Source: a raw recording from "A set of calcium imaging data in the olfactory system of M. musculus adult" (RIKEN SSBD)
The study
The collection uses in vivo two-photon GCaMP imaging of sensory neuron cell bodies, their axon terminals in olfactory bulb glomeruli, and mitral/tufted cells, to compare activity during nasal airflow and during odors at several dilutions.

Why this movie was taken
It is one trial of a concentration series that also has a blank and other benzaldehyde dilutions. The mouse is living and tracheotomized, with artificial sniffing at one cycle per 0.6 s (inferred). GCaMP3 (brighter when calcium rises) is in mitral/tufted cells; that these are dendrites in glomeruli is inferred. Odor and dilution (benzaldehyde 1:2700) are read from the file label. Both panels show the same 509 x 24 µm strip, 0.66 µm per pixel. Top: fluorescence, gray, lightly smoothed. Bottom: dF/F against the mean of 48-53 s, blurred 4 µm: black no change, red +30%, yellow +80%, white +150% or more, blue -25%, cyan -50%. 207 frames, 0.106 s apart, each the mean of 3 scans, cover 48.0 to 69.8 s of a 73 s recording. Odor time was not recorded; about 55 s is inferred from sampled trials of the series. No motion or bleaching correction, so tissue shifts can also change the colors.

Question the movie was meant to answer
Does fluorescence in the strip change around the presumed odor time at this dilution, and if so where, in which direction and for how long?

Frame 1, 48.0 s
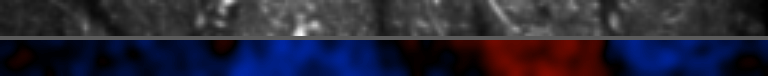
The strip probably crosses several olfactory bulb glomeruli, where mitral and tufted cells spread their apical dendritic tufts. Each glomerulus collects axons from sensory neurons expressing one odorant receptor; their glutamate depolarizes the tufts, calcium enters, and GCaMP3 brightens. Sister cells of a glomerulus share this input and are coupled electrically and by glutamate spillover, so their tufts tend to rise together, while periglomerular and other interneurons can suppress them. In other work, airflow alone drives some sensory neurons, so the artificial sniffs may pace activity without odor. The trial asks which glomeruli benzaldehyde at 1:2700 excites or inhibits against that background.

Now, about 7 s before the presumed odor, the tufts are not silent or uniform. One territory about 80 µm wide, bounded by darker gaps and crossed by a bright process that may be a dendrite, sits modestly above its own 48-53 s mean. The territory beside it and a broader one beyond a near-baseline stretch sit modestly below theirs. That glomerulus-sized patchwork suggests spontaneous or airflow-driven activity out of step between glomeruli, rather than a bulb-wide state. Because the reference includes these same seconds, "below" may only mean between bursts, not inhibited, and one frame cannot exclude tissue shift.

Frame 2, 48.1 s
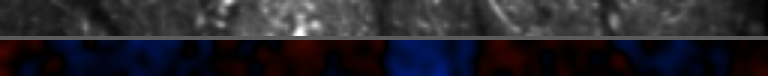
The glomerular tufts are fluctuating on a sub-sniff timescale, and neighbouring territories do not move together. The broad territory, about 100 µm wide, that sat below its mean is back near or slightly above it within 0.1 s. That weakens the idea that it was under sustained inhibition and favours a pause between bursts. The narrower stretch beside it, near baseline before, has dipped modestly, while the territory with the dendrite-like process has lost much of its excess, from about 10% to 2% above its mean. One frame is about a sixth of a sniff, so airflow input arriving at different phases in different glomeruli could produce such shifts, but a single step cannot show a rhythm.

The fall is within reach of decaying calcium if the tufts' true resting level lies well below the reference, which includes their bursts; GCaMP3 decays over a few hundred milliseconds in other cells [PMC4630588]. Tissue movement is a poor explanation, because structures hold their place to within about 0.1 µm and the territories change in opposite directions. This is baseline flicker, which any odor response must exceed or outlast.

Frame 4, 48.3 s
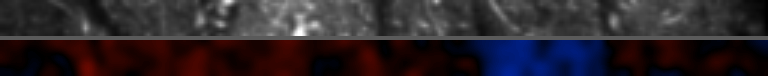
Neighbouring glomeruli are cycling out of step, each apparently as a unit. The tufts around the dendrite-like process continue the fall that began at 48.0 s, passing below their mean at 48.2 s and reaching about 10% below it now. Successive steps in one direction, each smaller than the last, fit calcium decaying between bursts. The narrow territory beside it recovers to about baseline. The broad territory peaks about 11% above its mean at 48.2 s, then loses more than half of that excess.

These shifts stop sharply at the dark gaps between territories, as expected if sister tufts share sensory input and electrical coupling while adjacent glomeruli serve different receptors. The staggered rise and fall over about 0.3 s, half a sniff, would suit airflow-driven input with different phases, but only repetition every 0.6 s would show that. Inhibition between glomeruli could also contribute; it is not needed to explain the dips.

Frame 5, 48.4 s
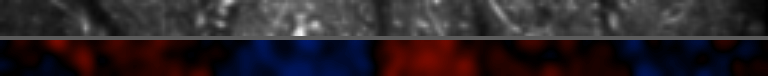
The glomerulus around the dendrite-like process has probably received a new burst of input: its tufts go from their deepest dip back to slightly above their mean in 0.1 s, without the long recovery expected of sustained inhibition. A volley of sensory glutamate reopening calcium entry across coupled sister tufts could lift the whole territory together like this. The narrow territory beside it keeps climbing and is now about 11% above its mean, while the broad one, which peaked at 48.2 s, drops below its own. The far territory beyond the dendrite-bearing glomerulus also slips slightly below.

The dendrite-bearing tufts were high at 48.0 s and lowest at 48.3 s, about half a sniff apart, and the broad territory's low-high-low course spans about 0.4 s. Both weakly support airflow pacing with different phases, but no full cycle has repeated. The broad territory falls over several frames rather than in one, as calcium clearing after a burst would.

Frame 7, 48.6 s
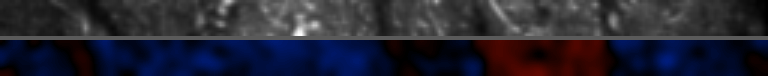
The tufts have nearly completed a cycle: the pattern at 48.6 s largely repeats that at 48.0 s, about one artificial sniff earlier. The dendrite-bearing glomerulus kept climbing to a peak at 48.5 s and is still above its mean, as it was at the start. The broad territory reached its lowest point at 48.5 s and is starting back up, the narrow one has fallen to about baseline, and the far territory is again below its mean.

This first return strengthens the idea that airflow paces the glomeruli. They peak in sequence, the broad and far ones at 48.2 s, the narrow one at 48.4 s and the dendrite-bearing one at 48.5 s, so sensory input probably reaches them at different phases, perhaps with local inhibition shaping the lag. One cycle could still be coincidence. Breathing movement within the image plane is too small to mimic it, since structures shift by less than 0.1 µm, although movement in depth cannot be measured here. Either way, the dips look cyclic rather than sustained.

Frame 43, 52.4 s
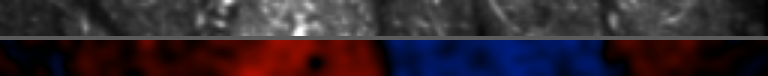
The tufts are still in the same baseline state as several sniffs ago: they cycle with a period of about 0.6 s and keep the same firing order. The broad and far glomeruli peak together, followed by the narrow one about 0.2 s later and the dendrite-bearing one about 0.1 s after that. At 52.4 s the first two are high and the other two low, much as at 51.8 s.

Recurrence at the sniff period, with stable lags, makes airflow pacing the best explanation. Probably each glomerulus's sensory neurons sense the airflow at a fixed phase, and local inhibition may sharpen the lags. The broad territory rises in about 0.25 s, mostly in one step, and falls over about 0.35 s, the mild asymmetry expected of a calcium burst followed by slower decay.

No glomerulus has settled high or low: swings stay near 10% either side of the mean, smaller in the far one. An odor response must now break or outgrow this rhythm.

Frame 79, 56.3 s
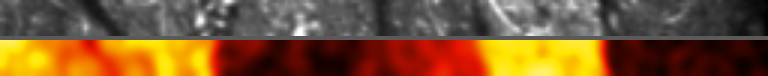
Benzaldehyde has probably reached the nose: at about 55.4 s a subset of glomeruli leaves the baseline rhythm. The broad territory and the part beside it toward the oblique dark band, probably a vessel, rise first, then the dendrite-bearing glomerulus 0.1 s later. The outer part, beyond the band, takes a first small step to about 25% and reaches about 75% on the following sniff. The dendrite-bearing tufts then stay at least 45% above their reference, reaching about 80% at 56.3 s. Because calcium no longer returns to baseline between sniffs, these tufts probably receive strong odor-driven glutamate each cycle, with GCaMP3's slow decay summing successive bursts.

Airflow pacing persists on top. The adjacent part peaks near 90% at 56.0 s and the outer one near 56.3 s, so they are probably separate glomeruli. The broad territory swings to about 45% but falls back near its mean. The narrow one still dips below its mean, yet its latest burst reaches about 24%, twice its usual size, so it is recruited more weakly. The far one jumps to about 20% at 55.7 s and is already sinking. A matching blank trial shows a similar jump there but no large rise in the outer, adjacent or dendrite-bearing territories, so the far one's onset may reflect the valve switching rather than odor.

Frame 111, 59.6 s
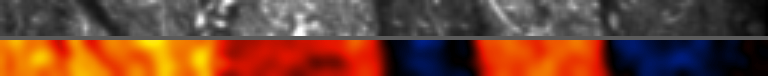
The odor response has become two-sided: some glomeruli stay excited while another is pushed below its reference. The far glomerulus lost its brief onset rise by about 56.4 s and has since stayed below its mean through whole sniffs, deepest (about 14%) from 58.7 to 59.3 s, with its sniff-locked swing roughly halved, so this is not just a pause between bursts. In the blank trial the same glomerulus stays above its mean, so the fall probably depends on benzaldehyde. Odor-recruited periglomerular or short-axon cells may be inhibiting its tufts or their sensory terminals, but benzaldehyde could also be reducing airflow-driven firing in its sensory neurons. Uniform bleaching cannot explain a loss beside persistent gains.

The dendrite-bearing glomerulus and both parts beyond the broad territory remain elevated throughout the sniff. The dendrite-bearing one now cycles between about 42 and 65%, against 58 to 82% near 56.3 s, and the adjacent one has also weakened, possibly from adaptation. A strip of the outer part beside the band does the opposite, climbing from below 40% to above 50%. The broad glomerulus still bursts to about 35-40% each sniff and then returns almost to baseline. The narrow one has lost its early gain and again swings about evenly around its mean, so its odor drive was brief.

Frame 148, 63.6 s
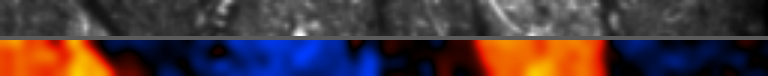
The benzaldehyde supply has probably ended, near 61.3 s, and the response has split: some glomeruli have returned to airflow-driven cycling while others remain excited. The adjacent part beyond the broad territory bursts to about 60% until 60.8 s, then collapses to small swings around its mean by about 62 s. The broad glomerulus loses its odor gain over the same sniffs. In the blank trial these two territories change at the same moment, as expected if a valve closes then. The outer part is still about 45% up, and the strip of it beside the oblique band, which climbed slowly to about 65% near 62 s, is about 50% up. The split along the band firmly supports separate glomeruli.

The dendrite-bearing tufts decline steadily, from 42-65% at 59.6 s to about 27-53%, with no step when the adjacent glomerulus collapses. Lingering odorant on sensitive receptors or sustained network activity could carry calcium past the supply; the steady decline may be adaptation.

The broad glomerulus now peaks only 1-5% above its mean and dips about 16% below, slightly deeper than before the odor, so its drive is modestly reduced, by inhibition or weaker sensory input. The far one crosses its mean again, so its suppression has lifted. The narrow one bursts more strongly than during the odor, to about 19% at 62.2 s, perhaps released from inhibition. The baseline order persists: broad and far first, then narrow, then dendrite-bearing.

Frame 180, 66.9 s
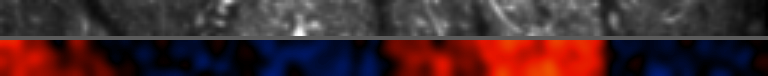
The benzaldehyde response is fading and the glomeruli are drifting back toward airflow-driven cycling, though recovery is incomplete. The outer glomerulus beyond the oblique band has fallen from about 45% above its mean to about 20-30%, and its strip beside the band has fallen faster, from about 50% to 10-25%. The dendrite-bearing tufts now cycle between about 15 and 40%, below their 63.6 s state at a matching sniff phase, but never return to baseline.

The broad glomerulus, which had peaked only near its mean, again rises 7-10% above it each sniff and dips 13-16% below, close to its swings before the odor. Its gain while the excited glomeruli decline argues against uniform bleaching. Probably residual odor is clearing, so receptor drive and the interneuron inhibition it recruits wane together; adaptation of the excited sensory neurons could contribute. The narrow glomerulus climbs to about 15% above its mean each sniff at most, and the far and adjacent ones make small swings around theirs. The firing order is unchanged, so the airflow rhythm has outlasted most of the odor response.

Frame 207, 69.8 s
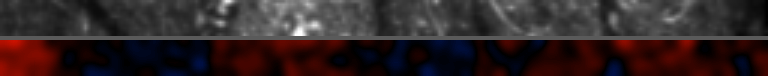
The dendrite-bearing glomerulus has largely shed its sustained benzaldehyde response and returned to sniff-paced bursting. The sharp contrast with 66.9 s is partly sniff phase, since the tufts are now at the trough of a cycle, but the whole cycle has also come down: peaks from about 40% to 30%, troughs from about 15% to 4%. The swing between them is unchanged, at about 26%. Probably steady drive between bursts has waned as odor clears, letting calcium be extruded before the next volley, while each burst remains as strong.

The outer glomerulus alone stays raised throughout the sniff, at roughly 10-20%, so its response outlasts the movie; its strip beside the band is back near baseline. Its receptor may be more sensitive to lingering odorant, but residual network drive or slow drift remains possible.

The broad glomerulus steps within one frame from about 9% below its mean to 5% above it and still dips about 16% below, so its swings are nearly those before the odor, around a slightly lower level. The far and narrow ones cross their means, and the firing order persists.

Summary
Sensory axons of one receptor type drive the mitral/tufted tufts of each glomerulus, so calcium rises and falls together within a territory, while interneurons can restrain it. From 48.0 s to about 55.3 s the glomeruli cycled every 0.6 s, broad and far first, then narrow, then dendrite-bearing, probably paced by airflow. At about 55.4 s the broad and adjacent glomeruli rose, followed within 0.1-0.2 s by the dendrite-bearing and outer ones; the outer reached full strength one sniff later. The narrow glomerulus gained only briefly. The far one jumped, then sank below its mean from 56.4 s until about 61.5 s. Near 61.3 s, probably the end of odor supply, the adjacent and broad glomeruli fell abruptly, to near baseline and slightly below it. The dendrite-bearing glomerulus declined smoothly from about 57 s onward, without a step at that moment, and was bursting from near baseline at 69.8 s. The outer one faded from about 62 s and ended 10-20% up, with its strip beside the oblique band near baseline. The sniff rhythm persisted throughout.

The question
Yes for the change itself. Fluorescence rises from about 55.4 s in the dendrite-bearing, outer and adjacent glomeruli, to about 80-90% at sniff peaks, and in the broad one to about 45%. The adjacent and broad rises end at 61.3-62 s; the dendrite-bearing one lasts until nearly 70 s and the outer one beyond. The far glomerulus falls by about 10% on average until about 61.5 s. Afterward the broad one sits only about 6% below reference, dipping to 16% each sniff, with near recovery. In-plane movement is about 0.1 µm, too small to matter, and territories of opposite sign argue against bleaching. The blank trial, whose field is shifted by 13 µm, shows no large rise in the outer, adjacent or dendrite-bearing territories, so these gains are probably due to benzaldehyde. The blank is not flat, however: from about 55.2 to 61.3 s the broad glomerulus falls about 30% and the far one rises about 10%, probably because switching the valve alters airflow or background odor. The far fall here is therefore opposite to the blank. One trial cannot show whether it is synaptic inhibition or reduced sensory drive.

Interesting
1. Glomeruli kept their firing order across sniffs: narrow 0.2 s and dendrite-bearing 0.3 s after the broad one, with the narrow one's lag lengthening to nearly 0.3 s during odor. This could reflect receptor-specific airflow sensitivity, background odor or local inhibition. I am confident of the order, not its cause. Changing sniff rate, stopping airflow, or imaging sensory terminals simultaneously would test it.

2. Three excited regions followed different courses. Most of the outer glomerulus reached a plateau by 56.3 s, its 25 µm strip beside the band climbed until about 62 s, and the dendrite-bearing one declined from 57 s straight through the end of odor. The strip may be another glomerulus. In other trials the dendrite-bearing territory rose more at 1:8100 but fell below reference at 1:300 and 1:100. In awake mice, many mitral/tufted glomeruli also rise and then fall with concentration, attributed to growing inhibition [PMC11908152]. Clearing odor could therefore reshape its decline. I am confident of the courses, not the mechanism; measuring odor concentration alongside terminals and tufts would separate these.

3. The broad glomerulus rises with benzaldehyde although the blank silences it, then lacks the roughly 20% rebound the blank shows after 61.3 s. Delayed interneuron inhibition or adapted sensory neurons could explain the missing rebound. I am confident of the contrast between these two trials. Repeated blanks, plus blocking GABA receptors locally while imaging terminals, would test the cause.

